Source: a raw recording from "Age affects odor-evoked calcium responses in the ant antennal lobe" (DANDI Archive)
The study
The authors image odour-evoked calcium signals in the antennal lobe of living clonal raider ants (Ooceraea biroi), about two weeks old (nurse-like) or two months old (forager-like), to ask whether odour coding differs with age. Stimuli are five general odorants, two alarm pheromones or paraffin oil solvent; odours are at 3% or 48%.

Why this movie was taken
It is one of many recordings in that collection, not chosen for what it shows. A 61-day-old line B worker was given 48% 3-hexanone, a general odorant, triggered from 2.4 to 7.4 s. GCaMP6s is in Orco-positive olfactory sensory neurons and reports calcium in their axons in the glomeruli. Right antennal lobe; up is lateral, right is anterior. Top row: mean of 4 planes 25-70 µm deep; bottom row: mean of 4 planes 85-130 µm deep. Left: fluorescence, contrast set per row. Right: dF/F against the first 3 volumes (dark grey none, brighter a rise, black a fall). Two-photon, 40 volumes 1.21 s apart, 0-47.18 s; 0.385 µm per pixel. Only 8 of 33 planes are used, so glomeruli elsewhere are missed. Planes are aligned in x and y only; depth motion and bleaching are uncorrected and can also alter brightness.

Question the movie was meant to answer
Does calcium change in the antennal lobe around the odour pulse and, if so, where, when and for how long?

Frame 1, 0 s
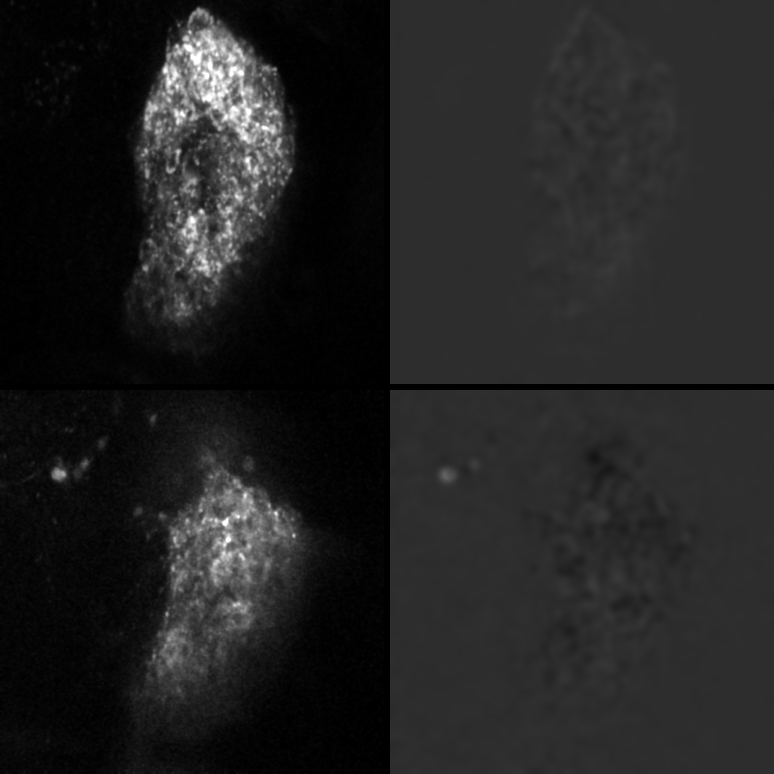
The axon terminals of Orco-positive olfactory sensory neurons fill the ant's right antennal lobe, and their resting GCaMP6s signal outlines it. In insects generally, neurons whose cell bodies lie in the antenna and which share an odorant receptor converge on the same glomerulus, where they synapse onto projection neurons and local interneurons; clonal raider ants have roughly 500 glomeruli. Odour binding opens receptor-Orco channels, spikes reach the terminals, and calcium entry there drives transmitter release and brightens GCaMP6s. The pulse of 3-hexanone will test which glomeruli receive that input and for how long; the postsynaptic neurons are unlabelled.

Before odour, the terminals hold only baseline calcium. In the superficial planes they form densely packed, granular and partly ring-like clusters around a dimmer centre, probably fibre tracts or neuropil with few labelled axons. The deeper terminals look more diffuse, partly because of light scatter. No glomerulus stands out in dF/F: the superficial lobe is nearly flat, and the deep lobe is faintly mottled and slightly low laterally, within what small depth motion could cause. One compact spot posterior to the deep lobe is raised, but it lies outside the glomeruli and its identity is uncertain. This volume also contributes to the baseline, so these differences reflect pre-odour fluctuation.

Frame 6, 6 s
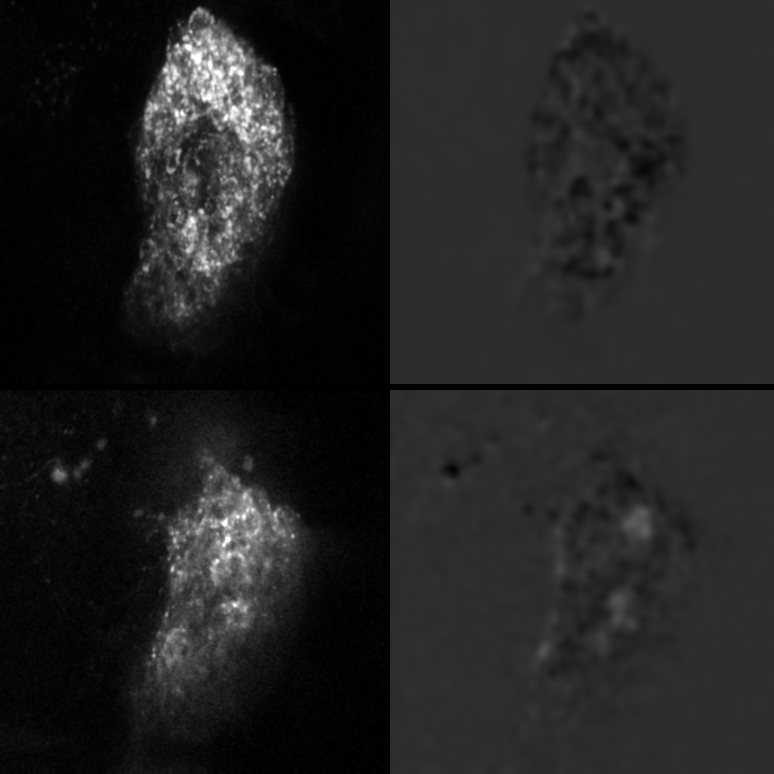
Sensory neurons feeding a small part of the deep lobe have probably begun to answer 3-hexanone: calcium rises by roughly 15% in two compact, roughly glomerulus-sized patches, one anterolateral and one nearer the middle with a fainter medial extension. Both are absent at 5 s and appear together at 6 s, about 3.6 s after the trigger. Spike-driven calcium entry normally follows receptor activation well within a second, so much of this lag is probably odour travel to the antenna, plus the slow rise of GCaMP6s. Input confined to a few patches would fit terminals sorted by receptor.

A thin line along the posterior edge, faintly raised since about 2 s, strengthens in the same volume while the lateral rim darkens, suggesting tissue movement too, so persistence of the patches will be the test. The superficial terminals show no clear rise; their mottled fall began by 1 s, before odour, and fits motion or bleaching better than inhibition. The spot outside the lobe also dimmed by the trigger, probably by shifting out of plane.

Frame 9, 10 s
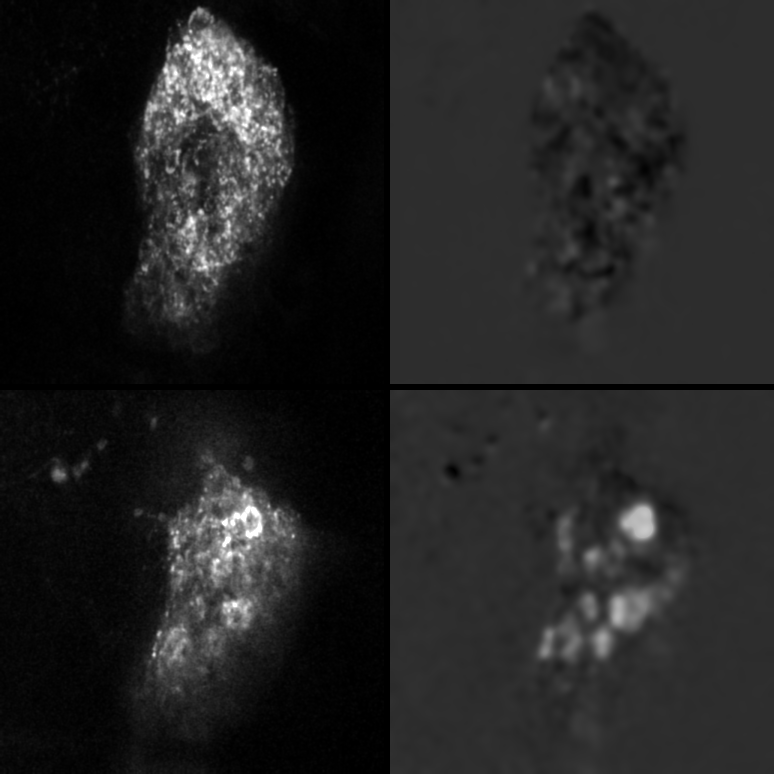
The sensory neurons are now clearly answering 3-hexanone: the two early patches persist and strengthen, and more glomerulus-sized patches join them, a pattern that tissue movement alone would not explain. Calcium in the anterolateral terminals climbs steeply by 7 s, where raw GCaMP6s traces a bright ring, as expected if axons end mainly in the glomerular rim, as in honeybees. Posteromedial patches are rising by 7 s, and by 8 s the middle patch has widened anteriorly while others light up between it and the anterolateral patch and along the posterior edge. At 7 s the middle core has passed half of its eventual rise and the anterior part only about a quarter, so this staggering is not just weak input emerging from noise. Receptors with lower affinity, recruited as odour builds up, could explain it.

After 8 s recruitment nearly stops, but calcium still climbs to a peak at 10 s, past the 7.4 s trigger end. Odour that arrives some 2-3 s late should also leave late, and slow GCaMP6s decay adds to that. The posterior-edge signal at 6 s was probably partly response, since its medial end grew with its neighbours. The superficial terminals remain mostly unresponsive; a dim rise just beyond the medial margin at both depths, from 8 s, may come from glomeruli outside these planes.

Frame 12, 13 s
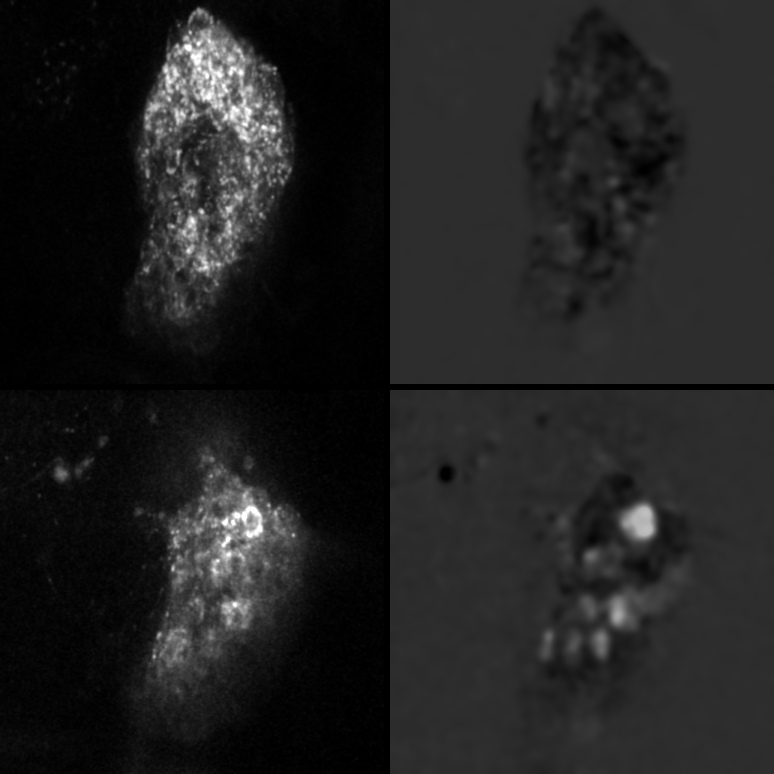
Calcium is now falling in the more weakly activated terminals, while the anterolateral ones stay strongly raised about 6 s after the trigger ended. From 11 s the middle patch loses brightness mainly on its anterior side, leaving a compact posterior core, and the posteromedial patches fade and separate by 13 s. The anterior part joined late and loses a larger share of its rise than the posterior core does, which fits lower-affinity receptors dropping out as odour clears; the general darkening cuts deepest into weak signals and may exaggerate this. Raw GCaMP6s in the anterolateral terminals slips only from about 79 to 71% above rest, no more than unresponsive terminals dim, so their calcium may not have fallen at all. They are probably still sensing residual odour or clearing a larger calcium load.

Most weaker patches dip at 11 s and partly rebound at 12 s, when the superficial lobe turns coarsely mottled, with scattered bright grains that vanish by 13 s. Tissue shifting in depth explains this better than a second burst or a superficial response. Terminals between the patches dip further below baseline at 13 s, and the posterior-edge signal nearly vanishes. Lateral inhibition by GABAergic interneurons could lower presynaptic calcium, but depth motion or bleaching could do the same.

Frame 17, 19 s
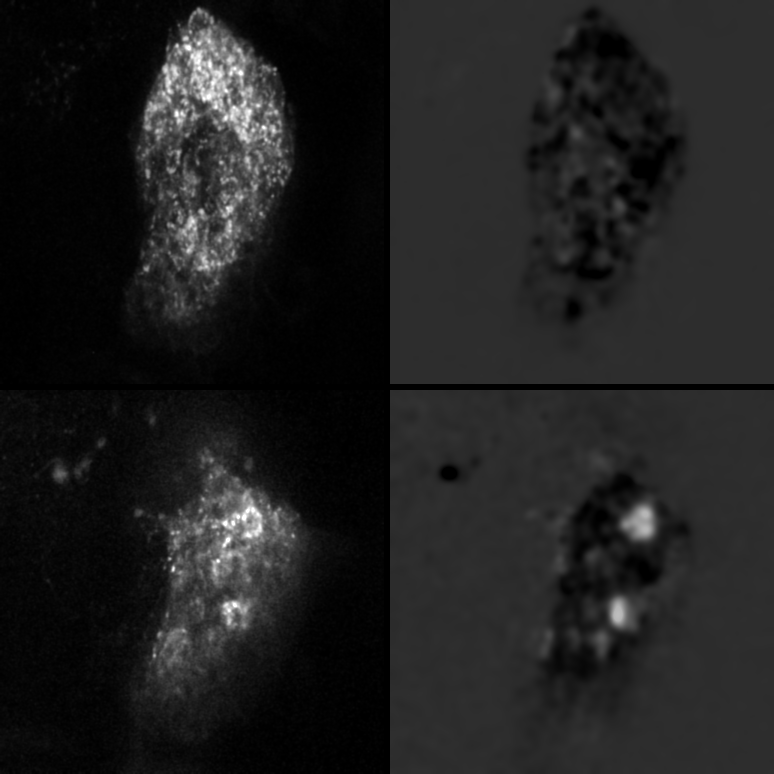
Most responding terminals are returning toward baseline, while the anterolateral and middle ones hold raised calcium almost 12 s after the trigger ended. GCaMP6s normally decays within a few seconds, so the sensory neurons are probably still firing to residual odour or clearing calcium slowly. The posteromedial patches fade gradually and are mostly faint by 19 s, and the middle patch has lost its anterior extension. The anterolateral ring is somewhat dimmer, about 56% above rest, but unresponsive terminals have dimmed in proportion, so a fall in its calcium is not established.

The middle core instead brightens again at 18-19 s, with a clearer raw ring. Renewed firing is possible, but many deep terminals between the patches darken at 19 s and the superficial lobe becomes more coarsely mottled. Depth motion could explain both by changing which terminals are sampled. Beneath this flicker the superficial signal has fallen smoothly by about 14% since the start, as bleaching or slow drift would produce. This widespread darkening makes lateral inhibition a weaker explanation for the dips between patches, though it does not exclude it.

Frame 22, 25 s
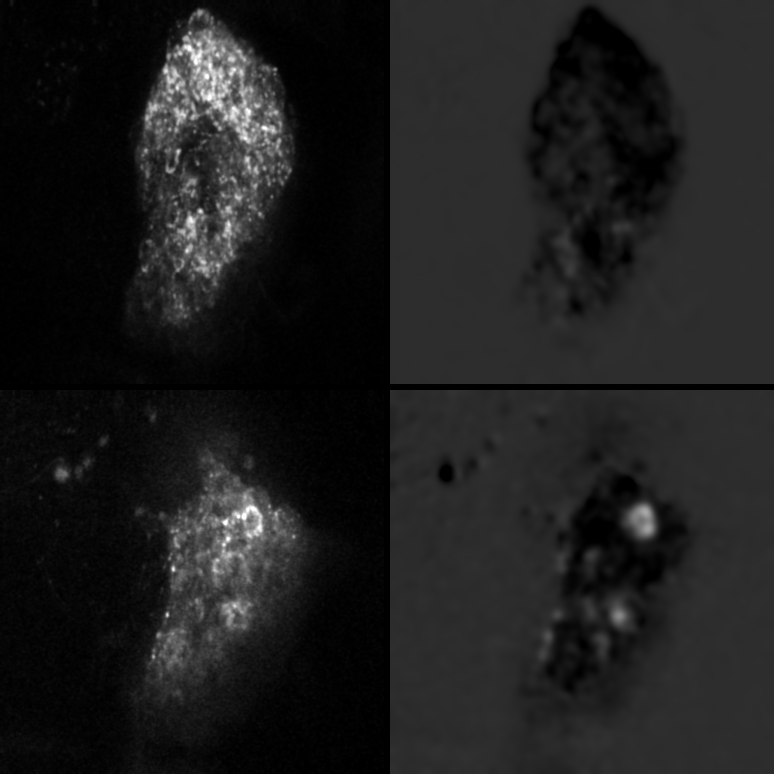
The middle terminals give a much weaker signal, while the anterolateral terminals still hold a clear rise about 18 s after the trigger ended. The middle core loses much of its brightness between 19 and 21 s, then dims unevenly to a weak patch by 24-25 s. Its raw ring blurs as this happens, so the brightening at 18-19 s was probably a brief depth shift rather than renewed firing, and some of the drop may be the tissue shifting back. The anterolateral terminals keep a sharp raw ring; their raw signal falls from about 56 to 42% above rest, but much of that matches the dimming of the lobe as a whole. Such persistence far outlasts GCaMP6s decay from a single burst. These neurons are probably still driven by residual 3-hexanone, perhaps through a more sensitive receptor, or are clearing calcium slowly. Fly olfactory axons can also show prolonged calcium responses after an odour ends (PMC5960692).

The superficial lobe darkens further, most evenly on its lateral side by 25 s, and has lost about a fifth of its starting signal. The fall is smooth and slowing, which favours bleaching or slow depth drift over a widespread fall in calcium; abrupt changes in mottling show that drift contributes too.

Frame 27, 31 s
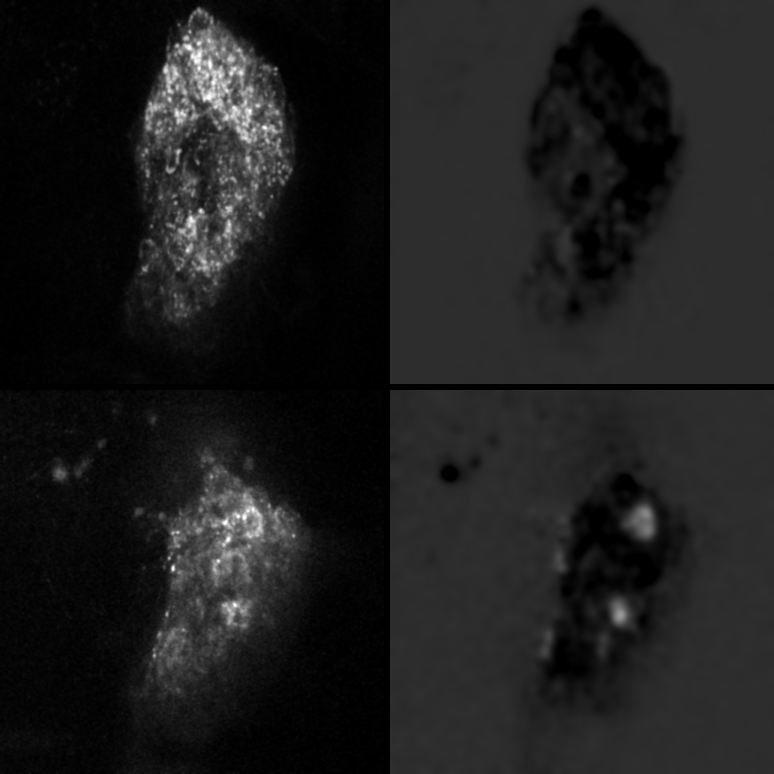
The sensory neurons ending in the anterolateral and middle patches still appear to hold raised calcium nearly 24 s after the trigger ended, while the weaker posteromedial inputs are almost lost in a darkening background. The anterolateral terminals decline slowly: their dF/F patch is slightly smaller and dimmer, and their raw ring falls to about 29% above rest by 31 s. This is now a little faster than the surrounding lobe dims, so some real loss of calcium is likely. No renewed recruitment is visible, so this fits gradual odour clearance or slow calcium removal.

The middle core instead brightens from 27 s, peaks at 29 s and falls back by 30-31 s. At 29 s the posterior edge and lateral tip are also brighter and the superficial lobe turns coarsely mottled, so a depth shift is likelier than a new burst of firing, as at 18-19 s. The middle signal at any one moment therefore depends on which part of the glomerulus is sampled, and its true decline cannot be read from single volumes. The deepening loss between patches still cannot be read as inhibition.

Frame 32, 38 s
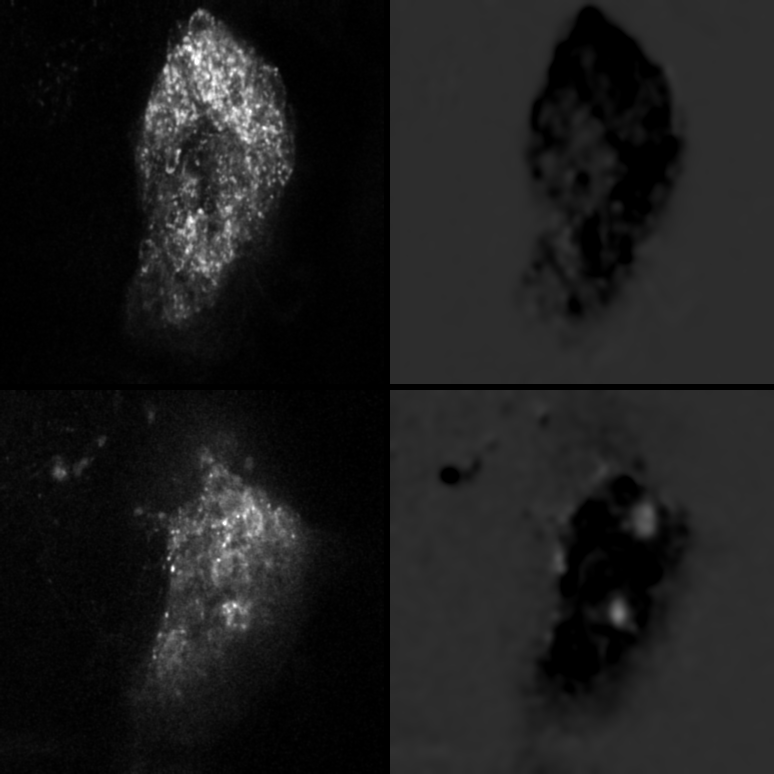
The anterolateral terminals lose signal faster in this interval, while the middle core fades unevenly but still stands out about 30 s after the trigger ended. The anterolateral dF/F patch shrinks and dims from 31 to 38 s, and its raw ring fades into the surrounding neuropil, ending only about 10% above its pre-odour brightness. The middle core also loses roughly a third of its raw rise, dipping at 35 s and partly recovering at 36 s, and now exceeds the anterolateral patch. Different receptor affinities or calcium-clearance rates could explain the changed ranking, but so could depth drift sampling the two glomeruli differently.

The last posteromedial traces are nearly gone, and no new terminals are recruited. Darkening deepens across the unresponsive terminals at both depths, to about a quarter below the start superficially and more in parts of the deep lobe, while a thin raised line appears at the lateral margin. That is what bleaching with some drift would produce. The same loss lowers the remaining responses, so the anterolateral decline is exaggerated: set against unresponsive deep neighbours, it still keeps most of its rise.

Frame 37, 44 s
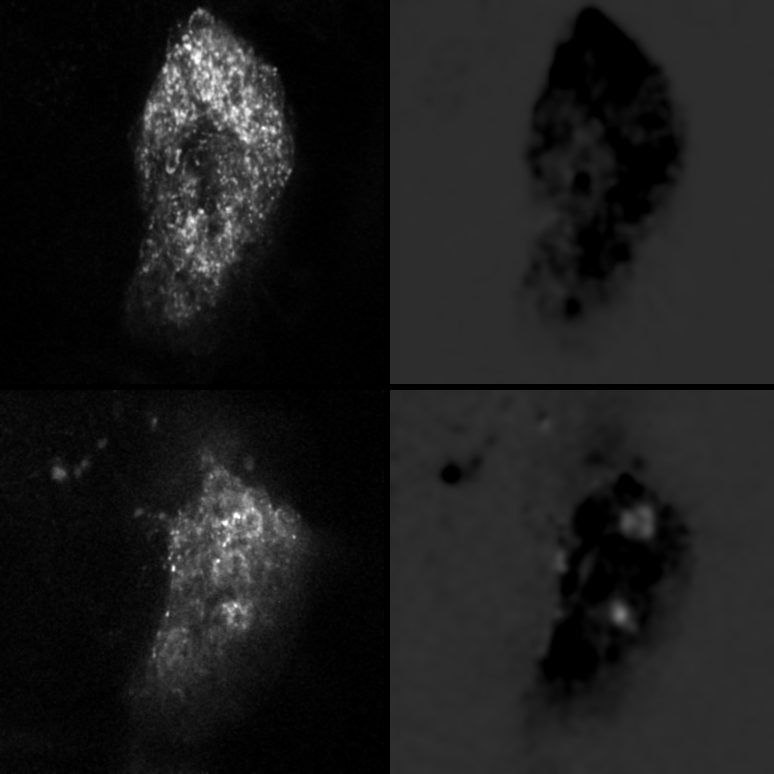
The sensory neurons ending in the anterolateral and middle patches still appear to hold raised calcium about 36 s after the trigger ended, and no new input is recruited. The anterolateral patch broadens and brightens slightly by 39-40 s, then keeps a squarish, uneven outline with a clearer raw ring at 44 s. The middle core does the opposite at 39 s, dropping briefly to about half of its rise and recovering by 40 s. Renewed firing is possible, but a fresh odour response so late is unlikely, and opposite changes in two glomeruli within a volume or two fit tissue shifting in depth. The raised line at the lateral margin points the same way, strengthening at 40 s and disappearing by 42 s. Both patches end close to where they began the interval.

Two glomerulus-sized patches outlasting the others still fits slow odour clearance at sensitive receptors, or slow calcium removal; this recording cannot separate them. The unresponsive terminals at both depths stay dark, as bleaching and drift would predict.

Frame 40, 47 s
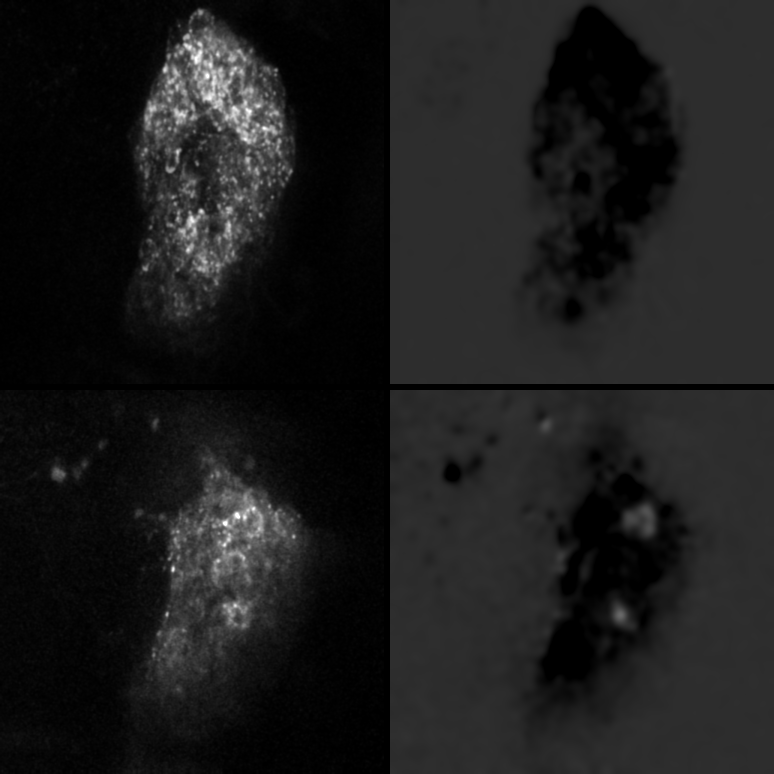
The sensory neurons ending in the anterolateral and middle patches still stand out nearly 40 s after the trigger ended, so any residual response outlasts the recording. Both patches keep their place and shape and end only slightly dimmer, a change no larger than earlier flicker. Each is now only about 10% above its pre-odour brightness, and the rest of the middle glomerulus is below it. Persistence therefore rests mainly on comparison with unresponsive terminals, which have lost roughly a quarter to a third of their signal. No new terminals are recruited. The small raised spot on the posterior edge fades by 47 s, as tissue movement at a boundary would explain.

Across the movie, calcium rose in a few deep patches at about 6 s, spread by 8 s and peaked near 10 s, then fell first in the weaker posteromedial inputs and the middle patch's anterior part. The superficial terminals sampled here never clearly responded. That the last two patches are also among the first to respond fits sensitive receptors still driven by residual 3-hexanone, though slow calcium removal is also possible. Bleaching and depth drift leave the late amplitudes, and the darkening elsewhere, uncertain.

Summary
Olfactory sensory neurons carry odour signals from the antenna to glomeruli, where spike-driven calcium entry at their terminals triggers transmitter release and brightens GCaMP6s. In insects generally, neurons sharing a receptor converge on one glomerulus, so an odour should activate a particular set. Before 3-hexanone, no glomerulus stood out. At 6 s, about 3.6 s after the trigger, calcium rose in an anterolateral and a middle patch of the deep lobe. By 8 s more glomerulus-sized patches had joined, posteromedially, centrally and along the posterior edge, and calcium peaked near 10 s, past the 7.4 s trigger end. From 11 s the middle patch lost its anterior part and the posteromedial patches faded, with only traces left by 38 s. The two early patches weakened but still stood out at 47 s, each only about 10% above its pre-odour brightness. The superficial terminals never clearly responded. They lost about 27% of their signal, smoothly, as bleaching or slow drift would produce, so late amplitudes and apparent falls are uncertain.

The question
The movie answers this partly. It shows clearly that calcium rises after the odour trigger, and where: compact patches in the deep planes, absent at 5 s, visible at 6 s and widespread by 8-10 s. The 10 s frame shows this best, with raised dF/F matching bright raw rings. Odour probably reached the antenna 2-3 s after the trigger, so it also left late. A second 3-hexanone recording from the same ant repeats the onset and much of the pattern, and an alarm-pheromone recording from it lacks the anterolateral rise. This supports an odour-specific response there, although no solvent trial was examined. Duration is less certain. The posteromedial inputs fade mainly between 11 and 25 s, whereas two patches outlast the recording relative to their darkened neighbours. Bleaching and drift blur their decay and prevent the falls elsewhere being read as inhibition. Most planes are not shown.

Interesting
First, two glomeruli still stand out nearly 40 s after the trigger ended, far longer than GCaMP6s decay after a brief burst. Against unresponsive deep terminals, the anterolateral one hardly declines until about 25 s and keeps roughly 70% of its rise at the end. Residual odour at sensitive receptors or slow calcium removal could explain this; prolonged calcium also occurs in fly olfactory axons (PMC5960692). I am only moderately sure of the late part, because in the repeat recording from this ant the anterolateral rise was smaller and had almost gone by the end. The middle core also flickers with depth shifts at 18-19 and 29 s. Bleach-corrected volumes, odour measured at the antenna and sensillum spikes would separate the causes.

Second, the two lasting glomeruli are among the first to respond, while the middle patch's anterior part joins late and fades early even after scaling for its size. That part may be a separate glomerulus with a lower-affinity receptor. I am moderately sure of the order; general darkening also hides weak responses sooner. A concentration series with faster imaging would test it.

Third, raw GCaMP6s in the anterolateral glomerulus forms a ring (7-25 s), suggesting sensory axons end mainly in its rim and leave the core to other processes. The fractional rise is nearly as large in the centre as in the rim (about 72 and 82% at 10 s), so the ring probably reflects where axons lie rather than activity limited to the rim. I am moderately sure; averaging planes could distort it. High-resolution stacks with labelled projection neurons and interneurons would test this.

